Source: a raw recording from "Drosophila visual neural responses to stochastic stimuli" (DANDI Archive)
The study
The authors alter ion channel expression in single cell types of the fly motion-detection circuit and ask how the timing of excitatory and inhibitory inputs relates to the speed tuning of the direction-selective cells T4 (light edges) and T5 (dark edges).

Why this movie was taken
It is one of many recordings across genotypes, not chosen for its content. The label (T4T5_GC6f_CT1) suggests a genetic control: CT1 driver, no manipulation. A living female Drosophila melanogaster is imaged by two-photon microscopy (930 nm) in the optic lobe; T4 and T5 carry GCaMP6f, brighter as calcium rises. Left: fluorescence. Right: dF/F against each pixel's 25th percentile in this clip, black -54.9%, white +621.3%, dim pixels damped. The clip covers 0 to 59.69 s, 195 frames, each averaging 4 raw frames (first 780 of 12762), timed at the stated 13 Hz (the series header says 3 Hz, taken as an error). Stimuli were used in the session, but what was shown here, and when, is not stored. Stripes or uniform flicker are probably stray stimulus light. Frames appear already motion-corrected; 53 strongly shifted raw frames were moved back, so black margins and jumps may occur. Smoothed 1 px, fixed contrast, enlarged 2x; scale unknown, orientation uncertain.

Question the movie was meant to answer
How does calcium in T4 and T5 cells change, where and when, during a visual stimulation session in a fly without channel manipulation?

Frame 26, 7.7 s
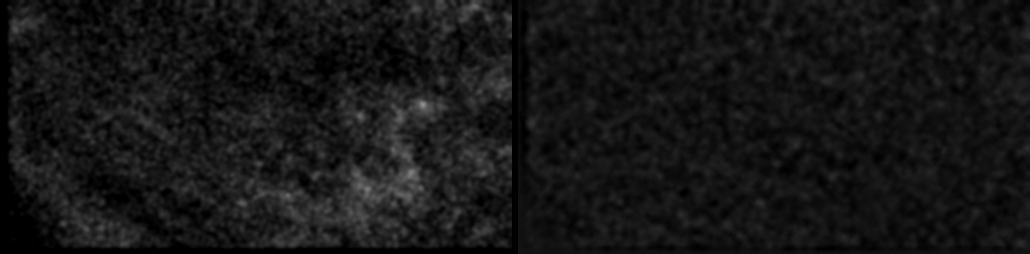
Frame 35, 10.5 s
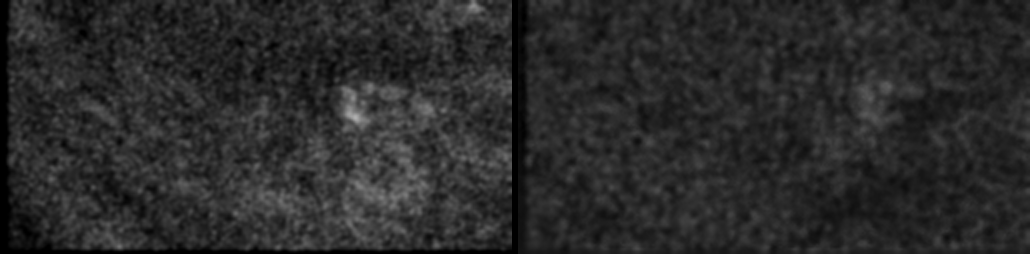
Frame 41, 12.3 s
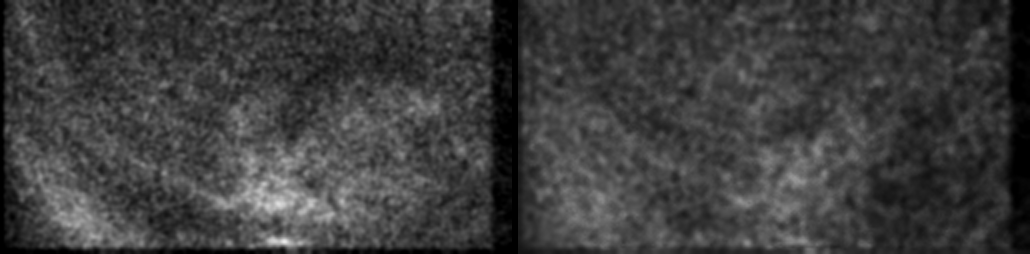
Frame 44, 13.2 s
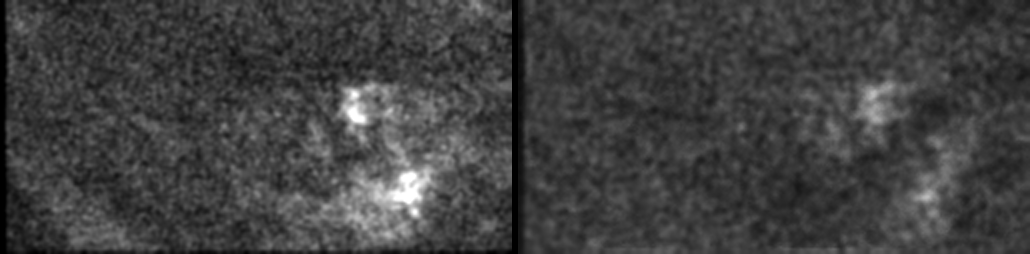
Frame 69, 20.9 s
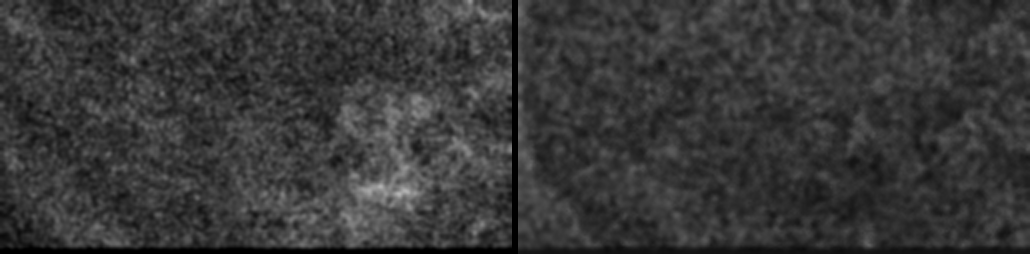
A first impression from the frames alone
One lobe responds twice in one brightening: before the wave starts far away, then again when the wave arrives. Frames show this lobe raised at 9.8-10.5 s, faded by 11.7 s while the distant neuropil is brightest, then much brighter at 13.2-13.5 s. The early rise recurs at 58.8-59.7 s, at a similar point of the next brightening. A single edge sweeping a simple retinotopic map should excite a site once. Inferences: terminals of cells with different receptive fields overlap here; the cells respond to the appearance of light elsewhere; or input is suppressed while the edge crosses other columns, for example by wide-field inhibition. No comparable early rise is evident in the darkening at 20.3-23.4 s.

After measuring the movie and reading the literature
One spot lights up twice per light sweep
In one fly's motion-sensing brain area, a small spot brightened, faded and brightened more strongly three seconds later during the one complete screen brightening of this kind, and its early rise came back in the next; whether one set of cells or two does this cannot be told.

In this one fly, one small spot became active twice in the only complete brightening of its kind. The early half came back in the next such brightening (2 of 2), but the clip ends before its late half. No cause can be tested: the stimulus is not stored, single cells are not resolved, and receptive fields were not mapped.

The sequence is clear. Above local background the spot rises from 81 to 283 at frame 34, returns to about 102 at frame 40, and reaches 550 at frames 44-45. In the trough, activity peaks in a neuropil across the field and then travels towards the cluster. The first reader saw this correctly.

The early rise follows the stimulus. Stray screen light acts as a clock with a 158-frame cycle; the two early half-rises are 158.2 frames apart at nearly the same light level. Stray light was subtracted, and neighbouring tissue did not rise. Averaging four raw frames cannot create two peaks 3.1 s apart, though it mixes cells. A fly movement locked to the stimulus is unlikely but not fully excluded.

The first reader proposed three causes: overlapping cells, responses to distant light, or suppression between peaks. Suppression is not needed, because the early fall decays much as other responses here do (time constants 4.3 against 5.0 and 4.7 frames). Between the other two I lean to overlapping cells with different receptive fields, at about 45%. The relative strength of early and late responses varies across the spot, and this variation repeats (r = 0.83). But evidence goes the other way too. Of 44 patches, 39 responded early and all 39 also responded late; none was early-only. The early pattern also resembles the dark-sweep response (r = 0.88), so it is not clearly a separate light-sensitive set. The opposite light sweep has no clear mirrored second peak, although much of it is clipped. A streak that seemed to feed the spot was dropped, because tissue beside it rose as well. The same cells answering distant light therefore remains open, as does a stimulus with two features. The rise begins about 1.5 s after brightening starts and is confined to one spot, which does not favour a general response to light; published control T4/T5 cells hardly respond to full-field flashes.

None of five other movies shows a lobe this clear; four have weaker candidate blocks, unconfirmed by repetition. CT1's role cannot be judged.

The source paper could not be opened. The nearest paper read, PMC13211874, separates individual T4/T5 terminals by their edge responses, so a spot mixing several terminals would be ordinary. What is left as new is one phase-locked, double-peaked spot in one fly.

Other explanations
1. Same cells respond to light elsewhere, with or without later suppression (about 20%). For: early pixels are all late pixels (39 of 39); absent in the dark sweep. Against: the half-rise lags the start of brightening by about 5 frames (1.5 s); confined to one spot. Suppression is not needed: the early fall has a time constant of 4.3 frames, like the late (5.0) and dark (4.7) decays.
2. Stimulus with two features, screen segments or another layout (about 20%). For: stimulus not stored; 10-12-frame gaps in some control blocks. Against: no obvious second step in the floor; most of the field has no second peak.
3. Contribution from another process or depth overlapping the spot (about 10%), e.g. out-of-focus tissue with its own timing. Not resolvable in one plane.
4. Focus or registration shift (about 3%). Against: frame 12 has a larger margin and no rise; rise persists as the margin shrinks; right half of the lobe flat; cycle-locked. A reproducible, stimulus-locked fly movement is not fully excluded.
5. Stray light (about 1%): uniform and subtracted.
6. Chance (about 1%): two onsets match the cycle within about 0.2 frame.

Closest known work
Nearest opened: PMC13211874. Same: T4/T5 axon terminals, GCaMP6f, ON and OFF edges, individual terminals separated by their responses; control T4/T5 hardly respond to full-field flashes, and T4 responds to light onset when C2 or C3 is blocked. Differs: no twice-responding spot in the passages read. Left as new: one phase-locked double-peaked spot in one fly, cause unknown.
PMC5582866 (opened): four T4/T5 subtypes in four lobula plate layers of a retinotopic neuropil, direction selectivity about 0.8; no double response in passages read.
PMC5047565 (opened): regional responses to diagonal motion; no double peaks in passages read.
PMC8371135 and PMC6917495: search results only, not opened.

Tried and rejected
Dropped on re-check: the faint streak as evidence for a separate process, because strips 14 px to either side of it also rose (53 to 90 and 92 to 108 at frame 34). Weakened: the claim that the early pattern marks a distinct set, because no patch is early-only and the pattern also resembles the dark response. Tested as artefacts: stray light, shifts and margins, saturation, chance timing. Averaging four raw frames (0.3 s) and 1-px smoothing cannot split one event into peaks 10 frames apart, but mix cells and blur onsets. Excerpting hides the second late peak and all later repeats. A looser detector was discarded: it flagged 257 blocks in the opposite sweep, many at frame 126, where the floor estimate dropped.

